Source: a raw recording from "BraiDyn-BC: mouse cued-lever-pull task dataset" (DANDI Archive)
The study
25 water-restricted, head-fixed mice learned over 15 sessions to pull a lever with the right forelimb within 1 s of a tone and hold it for water, during imaging of the dorsal cortex. Rest and sensory stimulation were also recorded.

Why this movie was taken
It is one recording of many, from training day 4 (81 of 200 trials rewarded), not chosen for what it shows. Male VGluT1-Cre::Ai162 mouse, 200 days old; GCaMP6s in excitatory neurons reports population calcium through the intact skull. Left panel: blue-excited fluorescence, fixed contrast. Right: blue minus violet dF/F (violet is the calcium-insensitive reference), against each pixel's 25th percentile in the clip, -8.3% black to +31.6% white; zero is dark grey and some vessel signal remains. Olfactory bulbs at top, visual cortex at bottom, left hemisphere left. 199 frames, 0-59.4 s, about 0.3 s each (9 raw frames averaged, blurring faster events); scale not recorded. Tones: successful pull 20.7, 26.7 s; too short 8.7 s; missed 3.8, 37.9, 42.8, 47.3, 51.5 s. Water: 21.0, 27.0 s. Other pulls include 12.1-16.5, 28.4-34.0, 55.5, 57.7-59.4 s; licks 21.2-22.0, 27.0-28.3, 30.8-31.7, 34.4-55.1, 56.1-59.1 s. Load-sensor movement is highest at 32-34 s.

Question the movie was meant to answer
How does activity across the cortex relate to tones, pulls, licking, water and body movement early in training?

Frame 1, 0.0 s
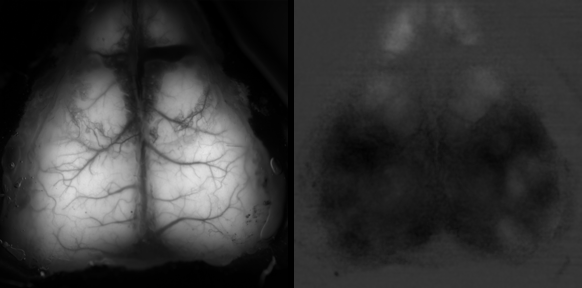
The dorsal cortex of an awake mouse lies under intact skull, from olfactory bulbs through frontal motor, then somatosensory and retrosplenial, to visual cortex, with pial vessels branching over both hemispheres. Excitatory neurons carry GCaMP6s; when they fire, calcium enters and fluorescence rises, so each pixel sums many cell bodies, dendrites and axons, weighted toward superficial layers. The sensor decays over hundreds of milliseconds, so brief bursts outlast the spikes. From other work, right forelimb movement should engage left motor and somatosensory cortex, licking should engage frontal and orofacial areas on both sides, and movement or arousal can raise activity across much of the cortex. The recording asks how these patterns accompany tones, pulls and water while the association is still being learned.

Now, before the first tone and with no pull or lick listed, most of somatosensory, parietal and visual cortex sits below its own 25th-percentile level, lowest in lateral somatosensory territory on both sides, suggesting quiet excitatory populations. The olfactory bulbs are above that level, more on the left, perhaps from sniffing-related input, and frontal cortex is slightly raised on both sides. Small lateral and posterior patches on the right are less depressed; residual haemodynamics could contribute to these differences.

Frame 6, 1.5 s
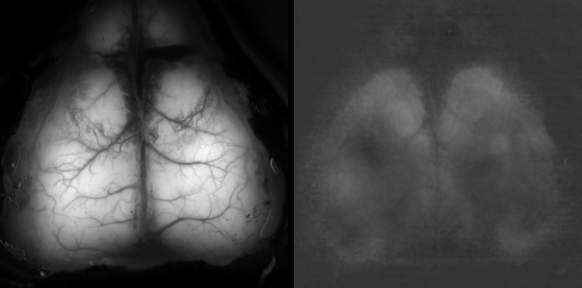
Excitatory populations across the dorsal cortex become active together without a tone, lever pull or lick, while the load sensor registers almost no body movement, so this is spontaneous activity or accompanies a small movement that sensor misses, such as whisking. Medial frontal motor cortex and lateral, probably barrel, cortex take their sharpest step together at 0.9 s on both sides, barrel cortex starting from the deeper low. Their positions fit whisker motor and whisker sensory cortex, which are directly connected (PMC6859494). Retrosplenial cortex follows at 1.2 s, and visual cortex rises above its own low reference only by 1.5 s. A left somatosensory patch, probably forelimb cortex, lags and remains the least active part of the sheet.

The near-symmetry suggests callosal coupling plus shared thalamic or neuromodulatory drive, probably a brief shift in arousal; a spontaneous cortical wave would look similar. Small foci in right somatosensory and left posterior cortex precede the broad rise, so local activity is superimposed on it. The olfactory bulbs fall back as the cortex rises, so they do not share this drive. The subsecond, ordered rise favours neuronal calcium over slow haemodynamics alone.

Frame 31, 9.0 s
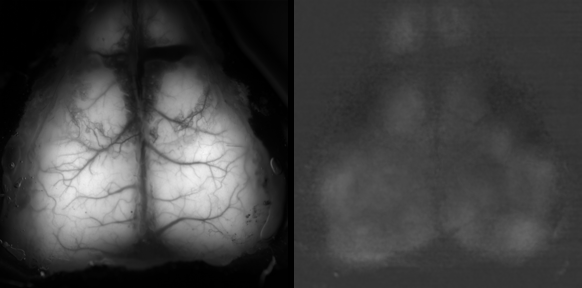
The cortex moves from broad co-activation to alternating bilateral networks, so a common drive cannot explain everything. By 2.7 s, before any tone, limb-related somatosensory populations on both sides fall below baseline while anterior frontal, retrosplenial and parts of visual cortex stay active. Frontal and lateral areas are already rising again from 3.3 s, before the missed 3.8 s tone, so the high activity at 3.9 s is not simply a tone response; retrosplenial cortex takes its largest step just after the tone, where a contribution is possible. Retrosplenial activity outlasts the lateral signal.

At 6.6 s, paired foci in lateral somatosensory cortex, probably barrel cortex, rise with medial frontal motor cortex, at positions matching whisker sensory and whisker motor cortex (PMC6859494). These areas are reciprocally connected and body movement is minimal, so whisking or whisker contact is a likely cause, though whiskers were not recorded. The foci fade by 7.8 s as more medial, probably limb-related, somatosensory cortex falls.

At 9.0 s, just after the 8.7 s tone but before the short pull is registered at 9.5 s, limb, visual and olfactory signals have begun to rise above baseline on both sides and frontal activity has weakened, with only a slight left excess. No forelimb feedback is due yet; a tone response or preparation for the pull could contribute.

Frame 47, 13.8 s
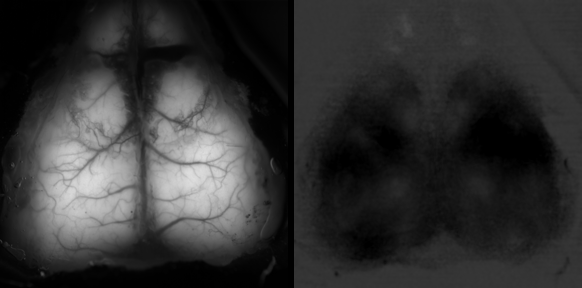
Bilateral limb and trunk somatosensory populations are recruited twice, each time around a brief lever pull. The first rise is already strong at 9.3 s and peaks at 9.6 s, around the too-short pull registered at 9.5 s, so it includes preparation or early movement as well as feedback; limb cortex also carries early information about upcoming pulls in other mice (PMC9671502). At 9.9 s activity surrounds a quiet, probably barrel-cortex patch on each side and extends into visual cortex while medial frontal cortex falls. Probable forelimb cortex is then somewhat stronger on the left, the side expected for the pulling limb. The pattern fades by 10.5 s; at 11.4 s paired anterolateral frontal areas are active while visual cortex is deeply depressed.

Anterolateral frontal cortex strengthens at 12.0 s, and sensorimotor and visual areas rise with the 12.1–12.3 s pull. The limb–trunk pattern peaks at 12.6 s and persists with compact paired foci at 12.9 s. Its symmetry in the trunk cores suggests whole-body bracing, and load-sensor movement is raised in both episodes.

At 13.8 s, with the lever no longer pulled, nearly the whole cortex drops, most deeply in right lateral sensorimotor cortex. Withdrawn common drive is likely; a haemodynamic residue could deepen it. The bulbs brighten with posterior cortex at 9.9 and 12.9 s, so they do not simply oppose the whole sheet.

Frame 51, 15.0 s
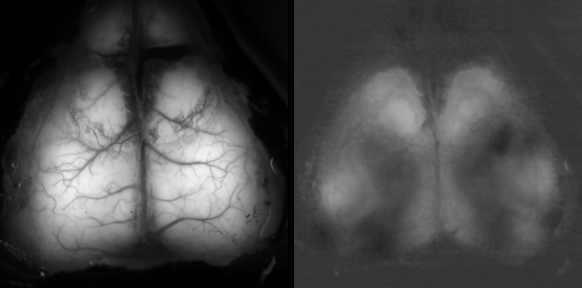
Medial frontal motor and lateral, probably barrel, cortex rebound together on both sides from a deep quiet phase, with no tone, around a brief lever deflection at 14.9 s. Suppression deepens through 14.1–14.4 s across lateral frontal and somatosensory cortex while the lever is at rest. Recovery begins at 14.7 s in medial frontal and retrosplenial cortex, then by 15.0 s spreads through frontal cortex and into the lateral foci, with its largest step in those last 0.3 s.

This repeats the pairing seen at 6.6 s without a listed pull, and load-sensor movement is low, so whisking or renewed arousal accompanied by a small paw movement is more likely than a deliberate pull. Limb–trunk cortex, prominent at 12.9 s, stays much weaker, suggesting a switch between networks. Medial frontal cortex is stronger on the left and a right anterior somatosensory patch, probably forelimb cortex, stays below baseline; a right-forelimb contribution is possible, but that patch was also among the most deeply suppressed.

The olfactory bulbs dip slightly by 14.4 s, before frontal cortex rises, so their opposition is not strictly simultaneous.

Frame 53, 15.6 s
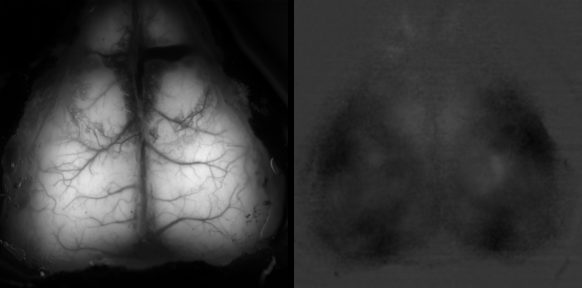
Excitatory populations shut down across the frontal–barrel network within 0.6 s, so the rebound was a brief volley, about as short-lived as the lever deflection it accompanied at 14.9 s. The largest fall comes by 15.3 s, in medial frontal motor and lateral, probably barrel, cortex on both sides. By 15.6 s anterolateral sensorimotor cortex is well below baseline, most deeply on the right, and raw fluorescence has dimmed too. Near-synchronous loss of shared drive, perhaps aided by inhibition, is likely; such a fast fall for GCaMP6s suggests firing stopped abruptly, though residual haemodynamics could deepen the trough.

Small somatosensory foci medial to the barrel territory stand out at 15.3 s and persist as their surroundings fall, probably in limb or trunk cortex. The right one is stronger, the opposite of what right-forelimb feedback predicts; left-limb or postural input is possible.

The olfactory bulbs stay low at 15.3 s, then rise very slightly as frontal cortex quiets.

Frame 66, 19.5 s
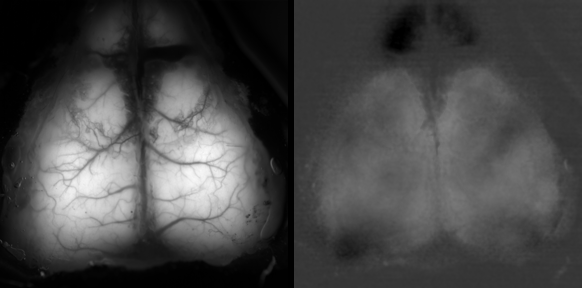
The cortex cycles through its alternating networks and reaches another bilateral co-activation about a second before the 20.7 s tone. Suppression first deepens across almost the whole sheet at 16.2 s. At 16.5 s, together with another brief lever deflection, medial frontal, lateral (probably barrel) and posterior midline cortex rebound, and they are still raised at 16.8 s. Load-sensor movement stays low, so, as at 14.9 s, a small paw movement may belong to the same arousal or whisking bout rather than cause it.

At 17.4 s activity has switched to anterolateral frontal and, weakly, paired limb–trunk cortex while barrel territory falls. No pull is listed, so this pairing does not require lever holding; postural adjustment or spontaneous network switching is likely. Visual cortex is then raised on the left but low on the right, and depressed on both sides at 18.3 s.

Medial frontal and barrel cortex recover by 18.9 s, and broad recruitment follows by 19.5 s, leaving left visual cortex behind. Arousal is a plausible shared drive. The olfactory bulbs darken as the cortex rises, but they also dipped with it at 16.2 s, so their opposition is not consistent.

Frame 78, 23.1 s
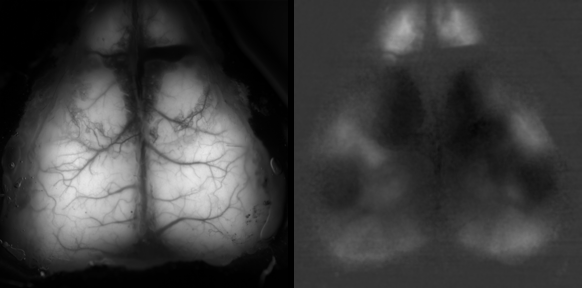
The rewarded trial recruits both hemispheres, then cortex sorts into a body–mouth–visual pattern while medial frontal motor cortex shuts down. By 20.4 s, just before the tone, the earlier co-activation has largely faded. Frontal areas rise first in the 0.3 s containing the tone and pull onset, and limb, mouth and visual areas follow from 21.0 s. Activity is widespread by 21.3 s, but tone, pull, water and first licks fall within 0.6 s, so their contributions cannot be separated.

At 21.9 s, paired limb–trunk and visual areas are strong, while medial frontal and barrel cortex fall. Probable forelimb cortex is stronger on the right, not what right-forelimb feedback alone predicts. Similar patterns at 9.9 and 12.9 s came without water, so this is not reward-specific.

Limb–trunk activity then fades although the lever is held until 22.3 s. Anterolateral cortex, probably orofacial somatosensory, strengthens by 22.5–22.8 s and stays active on both sides at 23.1 s. Because licks end at 22.0 s, sensor decay alone cannot explain this; swallowing or mouth movement is plausible. Just after release, left forelimb cortex also outlasts the right (about 11% against 2% at 22.8 s), so feedback from the returning right limb probably emerges here. The olfactory bulbs brighten as medial frontal cortex sinks, perhaps with sniffing.

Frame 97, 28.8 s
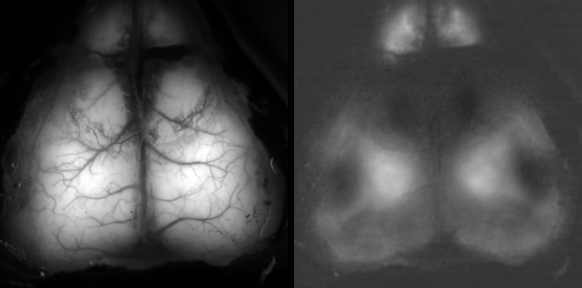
The second rewarded trial recruits limb and trunk somatosensory cortex on both sides, from a much quieter start. The body–mouth–visual pattern collapses by 24.0 s. By 25.8 s parasagittal frontal and retrosplenial cortex are active together while lateral sensorimotor cortex is deeply suppressed, probably an internally coupled midline state during stillness, since the load sensor is then at its lowest.

At 27.0 s, just after the tone and brief pull and at water delivery, most areas are only returning to baseline, so no large tone response is visible. Paired limb–trunk foci rise from 27.3 s and are strong by 27.9 s during licking. They persist at 28.8 s, after licking stops and another brief pull at 28.4–28.7 s, so licking alone cannot explain them.

Limb–trunk activity has now repeatedly risen around or within about half a second of a pull, with body movement also raised, favouring postural or limb signals over purely spontaneous switching. The right focus first extends further toward probable forelimb cortex; left forelimb cortex then climbs steeply with the new pull while the right does not, as right-forelimb feedback predicts. Visual cortex joins while barrel cortex stays low, and the bulbs brighten again.

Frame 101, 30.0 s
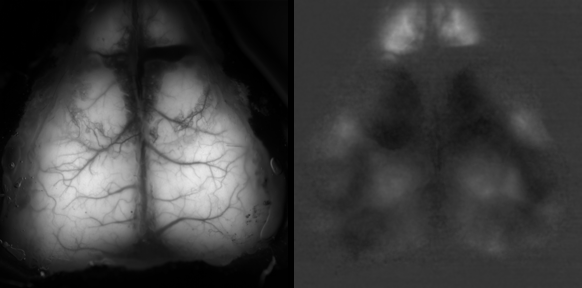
Limb and trunk somatosensory populations fall quiet on both sides after the brief 28.4–28.7 s pull and before the next at 30.6 s, so their signal ends with the movement rather than outlasting it. The paired foci stay strong to 29.1 s, then fade to slightly above baseline by 30.0 s, a pace that fits firing largely stopping followed by GCaMP6s decay. Visual cortex fades with them, more on the left.

Anterolateral, probably orofacial, cortex outlasts this collapse as compact bilateral foci, more extensive on the right. The same order followed the first reward, again with no licks listed, which strengthens the case for swallowing or jaw movement, though a recurring network sequence remains possible.

Medial frontal suppression deepens and spreads back toward the limb areas, with its darkest patch on the left at 30.0 s. Inhibition, lost input or haemodynamic residue could explain the trough. The olfactory bulbs stay raised while posterior cortex fades, so they do not simply track it.

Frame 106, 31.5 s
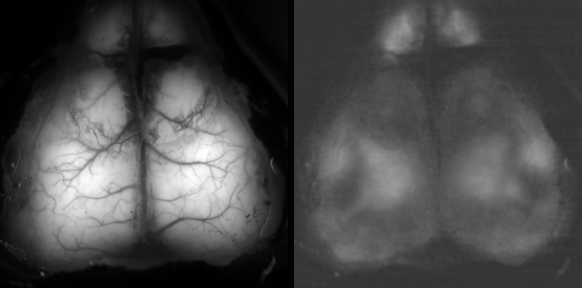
Limb and trunk somatosensory populations are recruited again as a new lever pull begins at 30.6 s and licking follows at 30.8 s. Frontal and lateral sensorimotor cortex first sinks to a deep trough at 30.3 s, with the limb–trunk foci surviving as faint islands. Recovery starts weakly by 30.6 s and takes its sharpest step by 30.9 s, so limb feedback, lick preparation and body adjustment overlap; load-sensor movement is already above average and climbs higher from 32 s.

Lateral, probably orofacial, cortex strengthens after the limb–trunk foci and is strong on both sides, more on the right, by 31.5 s. Tongue and jaw feedback fits, since the mouse is now licking. The left limb focus becomes stronger and extends forward and outward toward probable forelimb cortex, the side expected for the pulling limb, while the lever is held; the asymmetry is modest.

Barrel cortex lags, and medial frontal cortex only returns to slightly above baseline. The bulbs dim a little with the trough but stay bright, so frontal recovery need not quiet them.

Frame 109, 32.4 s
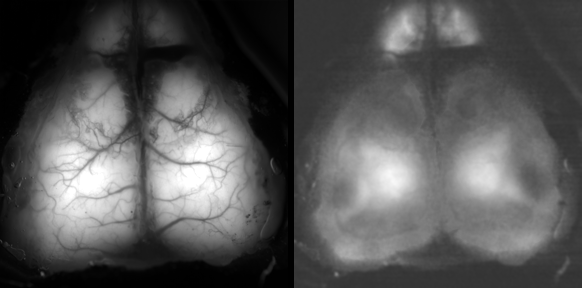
Body movement now probably drives limb and trunk somatosensory cortex to its strongest response so far. Both foci climb from 31.5 s, take their largest step by 32.1 s as load-sensor movement enters its peak, and are still rising at 32.4 s; raw fluorescence brightens there too. The brightest cores lie posteromedially, probably in hindlimb–trunk cortex, and are nearly matched across hemispheres, so bracing or stepping fits better than right-forelimb feedback alone. Probable forelimb cortex in front of them is stronger on the left, about 23% against 17%, so a right-limb contribution from the pull, held to 32.2 s, is superimposed.

A weaker rise spreads through frontal, midline and visual cortex by 32.1 s, consistent with movement-linked arousal. Fine vessel edges appear then, probably residual blood-flow signal because the tissue shows no measurable shift; they cannot explain the broad foci. Barrel cortex stays comparatively low, so recruitment is selective.

Right lateral face cortex peaks at 31.8 s and fades by 32.4 s, just after licking stops at 31.7 s. It therefore separates from the limb response and fits mouth input. The olfactory bulbs also strengthen, perhaps with faster sniffing.

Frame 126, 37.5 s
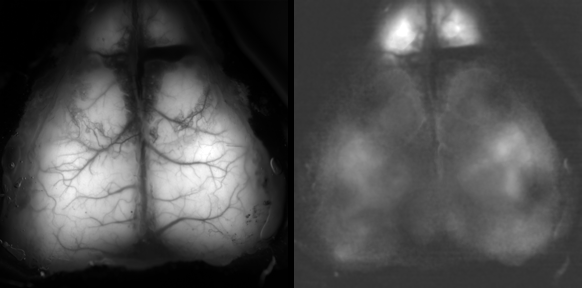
Limb and trunk somatosensory cortex reaches its strongest response so far during peak body movement, then quiets, and activity shifts forward into forelimb-related territory as licking resumes. The left core leads at 33.3 s, and the right matches it by 34.2 s, though both near the display ceiling. Right-limb input may contribute to the early left excess, but the strong bilateral response still favours bracing or stepping.

The steepest fall, by 34.8 s, follows the last lever contact at 34.0 s and the end of peak movement, as expected if limb feedback drops and GCaMP6s decays. Activity meanwhile extends forward and outward, especially on the right, just after licking restarts at 34.4 s. Its right peak lies about as far medial to barrel cortex as forepaw cortex does in other mice (PMC13313688) and well medial to mapped tongue–jaw cortex (PMC6859494), so it is probably forelimb cortex, with a weaker signal in the adjoining mouth area. It fades more slowly and persists at 37.5 s with licking, long after the last water. A raised or braced left forepaw, or paw contact with the spout, could drive it alongside jaw and tongue input. Its decline despite continued licking suggests adaptation or waning arousal.

Visual and frontal signals also subside, while the olfactory bulbs brighten further from 35.4 s toward their display ceiling, perhaps through sniffing, so they do not follow the movement-linked cortical surge.

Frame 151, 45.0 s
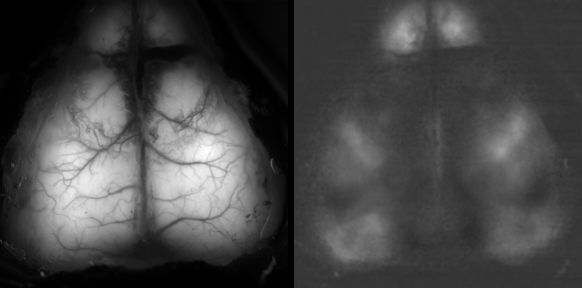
Forelimb-related cortex stays active on both sides through sustained licking while the rest of the dorsal sheet settles near baseline, so the mouse seems engaged at the spout for water that does not come rather than in pulling. The paired foci, probably forelimb cortex with weaker spread into adjoining mouth cortex, persist throughout and stay stronger on the right. They weaken by 39.9 s, recover on the right by 41.4–43.8 s, and by 45.0 s sharpen into mirror-image oblique bands running from forelimb toward mouth territory. This recovery argues against the simple adaptation I suggested; forepaw posture or varying lick vigour could modulate the input, since no pull is listed and body movement is modest.

The missed tones at 37.9 and 42.8 s bring no shared, lasting response and no clear frontal motor recruitment, as expected if tone and action are weakly linked, although auditory cortex lies mostly outside this view. Retrosplenial cortex rises at 39.3–39.9 s and again at 43.5 s; visual cortex is low at 43.8 s, then recovers on both sides from 44.4 s and is still raised at 45.0 s as retrosplenial activity fades. Internal state or eye movements could drive this switch. The olfactory bulbs, near their display ceiling until about 40 s, then decline gradually despite continued licking, so licking alone does not set their level.

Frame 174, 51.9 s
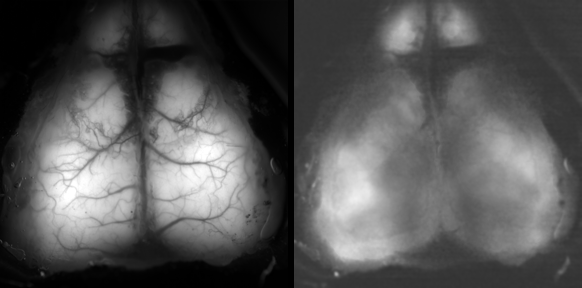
Excitatory populations across most of the dorsal cortex surge together by 51.9 s, strongest in left lateral somatosensory cortex, probably barrel cortex, and including medial frontal motor cortex. The cortex-wide level is flat for about a second beforehand and first jumps in the 0.3 s after the missed 51.5 s tone, so the tone could have evoked arousal or whisking. The missed tones at 37.9, 42.8 and 47.3 s brought no comparable surge, however, so chance timing remains possible. With no pull listed, this is not evidence of a learned motor response. The frontal–barrel pairing recalls 6.6 and 15.0 s; stronger whisker input on the right could explain the left excess.

Earlier, the paired forelimb and mouth-related foci broaden while barrel patches stay low and visual cortex strengthens by 48.6 s. Frontal and somatosensory cortex then fall below baseline at 49.5 s, sparing visual cortex and a small right focus at the forelimb site, before recovering by 50.7 s. Because licks are listed throughout, licking does not guarantee sustained forelimb or mouth-cortex activity; a pause within the bout or withdrawn common drive is possible. The olfactory bulbs stay raised, dimming by about a third in the trough.

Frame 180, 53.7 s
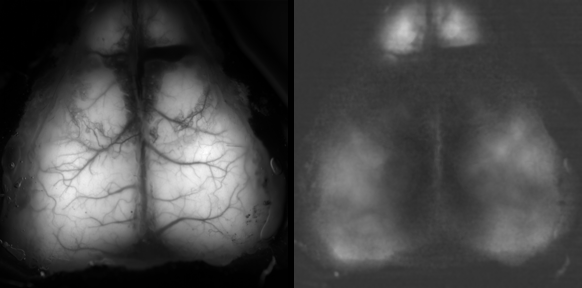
The co-activation comes in two waves and then breaks up. Left barrel activity weakens slightly by 52.5 s, then at 52.8 s rebounds above its first peak, together with right barrel, medial frontal and olfactory bulb signals, perhaps from renewed whisking or sniffing; body movement is somewhat above average. The main fall follows from 53.1 s, taking medial frontal and retrosplenial cortex to about baseline by 53.7 s while lateral somatosensory and visual cortex stay active.

From the second peak this decline takes about a second, slower than the 15.0–15.6 s collapse, so firing probably tapers under continuing sensory drive rather than stopping at once. The left excess also shrinks: barrel cortex remains slightly stronger on the left, but patchy right anterior somatosensory foci, probably forelimb with neighbouring mouth cortex, are again the stronger anterior signal. That resembles the earlier licking pattern, and licks are still listed. With no pull, the surge after the missed tone still looks more like arousal or whisking than an action command. The bulbs' rise with cortex at 52.8 s again weakens any fixed opposition.

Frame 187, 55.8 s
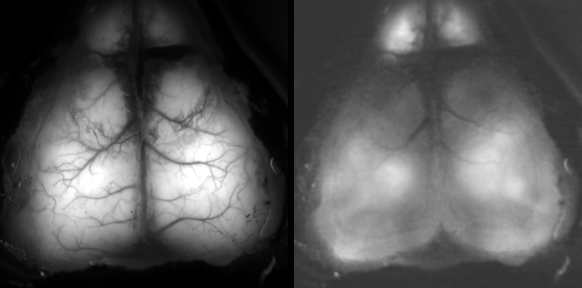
Limb and trunk somatosensory populations on both sides switch on sharply around the lever pull at 55.5 s, after a quiet phase. Until 54.6 s visual cortex wanes while moderate forelimb and lateral somatosensory activity holds with continued licking. A weak bilateral rise, largest in barrel cortex, is present by 55.2 s, as licking stops and just before the pull is listed. The big limb–trunk steps follow at 55.5 and 55.8 s, and raw fluorescence brightens too.

The early rise suggests arousal, whisking or postural preparation as well as limb feedback. The left focus is compact; the right is broader, reaching toward probable forelimb cortex, so right-forelimb feedback alone again fits poorly.

Medial visual and retrosplenial cortex lag, then join by 55.8 s with a modest frontal rise, as movement-linked arousal would predict. Sharper vessel edges suggest a haemodynamic residue, but not the broad foci. The bulbs brighten too, perhaps with sniffing.

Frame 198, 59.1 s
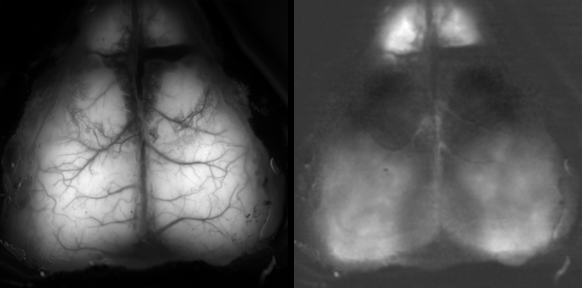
Limb and trunk somatosensory populations wind down on both sides, although another pull begins at 57.7 s and is held. The paired foci fade gradually and show no renewed surge by 59.1 s, which weakens my claim that limb–trunk activity reliably follows pulls. Load-sensor movement stays well above average, so neither lever holding nor overall body movement alone sets the level; adaptation or a different kind of movement is possible.

Somatosensory activity also shifts outward. A compact right lateral focus, probably posterior barrel cortex or its border with trunk cortex, peaks at 56.4–56.7 s, then a broader left lateral band peaks at 57.6–57.9 s. Separate whisker contacts or movements on each side could explain this order. Posterolateral visual cortex remains active after these signals weaken.

Frontal cortex dims by 56.4 s and both sides dip a few per cent below baseline by 59.1 s, despite licking and pulling, so neither action requires broad frontal co-activation. Tissue beside the middle of the midline falls too, while posterior retrosplenial cortex holds. Midline vessels switch from dark at 57.0 s to bright at 59.1 s, so residual blood-flow signals may contribute to these dips. The olfactory bulbs stay bright.

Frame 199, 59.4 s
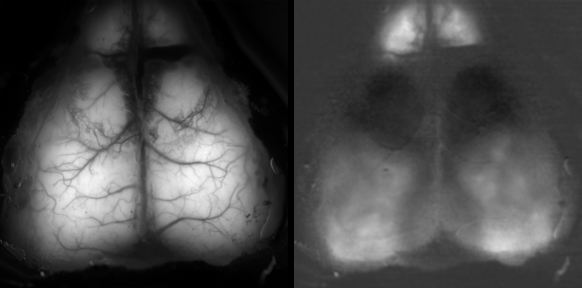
Frontal motor populations on both sides fall slightly further, to about 4% below baseline at their darkest, so the dip seen at 59.1 s was still deepening, though it remains shallower than the 30.3 s trough. The lever pull is still listed and licks have just ended at 59.1 s; losing mouth-related drive could contribute, but the decline began during licking. Waning shared drive or inhibition is more likely. The midline vessel signal dims while the frontal dip deepens, so the vessel artefact and the dip probably do not share one simple cause, although haemodynamic residue remains possible.

Limb–trunk and lateral somatosensory cortex both fade slightly without a new surge. Visual cortex stays active and the olfactory bulbs dim but remain bright, so the decline is regional.

The clip ends as it has often run: bilateral networks shift with body movement, mouth and paw use and probably arousal, while tones leave no consistent response and right-forelimb pulls only an intermittent left-sided excess in this early session.

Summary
Excitatory populations in the dorsal cortex are linked by callosal and long-range connections and share thalamic and arousal inputs, so areas often rise and fall as bilateral networks. GCaMP6s reports this as summed calcium, slowed by sensor decay. Before any tone, the cortex went from quiet (0.0 s) to broad co-activation (1.5 s), with almost no body movement. Medial frontal and lateral cortex, at positions fitting whisker motor and barrel cortex (PMC6859494), rose together at 0.9, 6.6 and 15.0 s and shut down within 0.6 s (15.6 s). Limb–trunk cortex formed a second network, active around pulls at 9.6, 12.6, 21.9 and 27.9 s and strongest at 32–34 s, during peak body movement. Probable orofacial cortex outlasted it at 23.1 and 30.0 s. Through the later licking, activity persisted mainly in probable forelimb cortex, with weaker spread into mouth cortex. A surge in two waves (51.9 and 52.8 s) faded by 53.7 s, limb–trunk cortex switched on at 55.8 s, and frontal cortex ended slightly below baseline beside active visual cortex (59.4 s).

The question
This movie answers it partly. Body movement has the clearest correlate: bilateral limb–trunk activity, strongest at 32.1–34.2 s; resting recordings from the same mouse show the same link without licking. Brief pulls usually come with a limb–trunk or frontal–barrel rise within about half a second, sometimes already begun beforehand, but a held pull at 57.7–59.4 s brings none. Forelimb cortex is stronger on the left at 9.9, 22.8 and 32.4 s, as the pulling limb predicts, but stronger on the right at 21.6, 27.9 and 55.8 s. Licking accompanies lateral face activity (31.5 s) and sustained forelimb-territory activity (37.5, 45.0 s), but this collapses at 49.5 s despite listed licks. Missed tones give no repeatable response; the 51.9 s surge started just after its tone, whereas three other missed tones brought nothing similar. Water cannot be separated from tone, pull and licking with two rewards. One clip cannot show learning, and 0.3 s averaging could hide brief responses.

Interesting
1. Frontal cortex falls below baseline on both sides while posterior areas or mouth and limb foci remain active (30.0 s, and more weakly 59.4 s). Inhibition or withdrawn thalamic drive is possible. The pattern is clear, the mechanism uncertain. Interneuron imaging and thalamic silencing, with a calcium-insensitive fluorophore control, would test it.

2. The olfactory bulbs, near baseline at 15.6 s, stay above baseline from about 28 s while cortex repeatedly changes state. In resting recordings from this mouse they rise with body movement without licking, so sniffing or arousal tied to movement is likelier than licking itself; blood flow could contribute. I am confident of the rise, not its cause. Recording respiration, pupil and odour exposure, then blocking nasal airflow, would test it.

3. The focus that lasts through 20 s of licking lies in probable forelimb cortex, stronger on the right, and behind the orofacial foci that outlast limb activity after both rewards. Left-paw posture or paw contact with the spout could explain it, and swallowing could explain the orofacial foci. My confidence is moderate for the positions and low for the causes. Sensory mapping, paw and face video, jaw muscle recording and a moved spout would test it.

